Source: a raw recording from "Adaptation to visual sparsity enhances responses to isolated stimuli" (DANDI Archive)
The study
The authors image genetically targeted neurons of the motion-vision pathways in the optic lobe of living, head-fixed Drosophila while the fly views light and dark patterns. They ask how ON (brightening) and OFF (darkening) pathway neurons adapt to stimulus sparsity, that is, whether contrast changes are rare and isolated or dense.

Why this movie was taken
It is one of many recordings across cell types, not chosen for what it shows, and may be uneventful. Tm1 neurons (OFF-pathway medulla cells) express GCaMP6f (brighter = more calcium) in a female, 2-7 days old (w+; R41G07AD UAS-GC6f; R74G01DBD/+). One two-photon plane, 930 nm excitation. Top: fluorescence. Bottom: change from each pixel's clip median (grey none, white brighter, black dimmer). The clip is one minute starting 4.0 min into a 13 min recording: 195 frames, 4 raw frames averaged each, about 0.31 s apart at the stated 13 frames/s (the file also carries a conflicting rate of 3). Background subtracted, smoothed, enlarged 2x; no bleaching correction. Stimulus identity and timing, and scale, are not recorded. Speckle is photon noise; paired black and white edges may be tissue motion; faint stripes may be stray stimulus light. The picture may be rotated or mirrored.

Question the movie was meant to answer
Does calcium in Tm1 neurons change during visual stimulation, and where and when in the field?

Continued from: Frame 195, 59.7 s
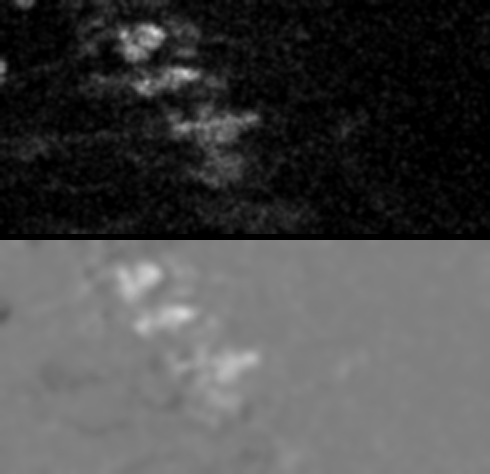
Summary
Tm1 cells relay darkening, column by column, from lamina input (mainly L2) to T5 in the lobula. In this movie, neighbouring arbors repeatedly took in calcium and cleared it, usually as local bursts. Two arbors surged by 2.2 s and were largely cleared by 3.4 s, while the third gave no strong response until about 9 to 10 s. Many arbors shared bursts at 20.3 to 20.9 s, 30.5 s, 48.0 s and 58.2 s, whereas the second dominated at 31.4, 38.2 and 43.1 s and the lowest at 40.0 and 52.0 s. From about 12 to 27 s the second arbor's ends and the branches flanking the uppermost core stayed at about half their median or less, while the uppermost core and the third and fourth arbors kept responding.

Rises often took one or two frames, as fast depolarization opening voltage-gated channels would produce. Signals lost half their excess in about 0.3 to 1.5 s, so drive probably ended sooner in some episodes than in others. The order of activation kept changing, and no constant delay ran along the row, which fits separate dark patches better than one repeated sweep, although the cells' input was never seen. The uppermost core and the second arbor's centre peaked lower after 45 s than before, but the fourth and lowest arbors did not, so there is no general loss of response.

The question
The movie answers partly. Calcium in Tm1 arbors clearly changes, and the changes are confined to the row of arbors and some neurites; the sparse area beyond stays nearly unchanged. The clearest evidence is the second arbor's centre, which surged nearly fourfold at 38.2 s while its own two ends stayed near their medians. At 20.3 s the third and fourth arbors lead instead, and at 59.7 s the uppermost core, second and third are high together. Sideways movement explains little of this, at most about an eighth of the variation in any arbor. Changes of depth cannot be measured and complicate weak changes and thin neurites, but hardly explain such local surges. Dips below the median are poor evidence for inhibition, because busy arbors rest well below it. Because stimulus identity and timing are missing, the movie cannot show that darkening caused any rise, exclude spontaneous activity, or test adaptation to sparsity.

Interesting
1. The second arbor behaves as three units: its near end, centre and far end are each uniform but vary largely apart, and each leads at some time (near end 32.6 s, centre 38.2 s, far end 54.5 s). Likewise the branches on either side of the uppermost core surge four- to fivefold at 41.5 s while the core does not, and alternate from 45.5 to 48.0 s. They probably belong to separately driven cells; I am fairly confident. Sparse single-cell labelling and volumetric imaging would test this.

2. The third arbor's long neurite and entry swelling are active with its branches at 34.8 s, but the neurite is below median while the branches are loaded at 59.7 s. The swelling tends to brighten with the edge profile, so a change of depth, or activity shared with that profile, is a serious alternative to compartmentalized calcium entry or a second cell. Confidence is low. Tracing one cell while imaging calcium with a calcium-insensitive reference, or imaging voltage, would separate these.

3. The second arbor's ends and the branches flanking the core went quiet for about 15 s and then recovered, while neighbours stayed active. Their columns may have received little dark contrast, or their input may have adapted; confidence is low. Known sparse and dense flashes aimed at those columns, with L2 imaged too, would tell these apart.

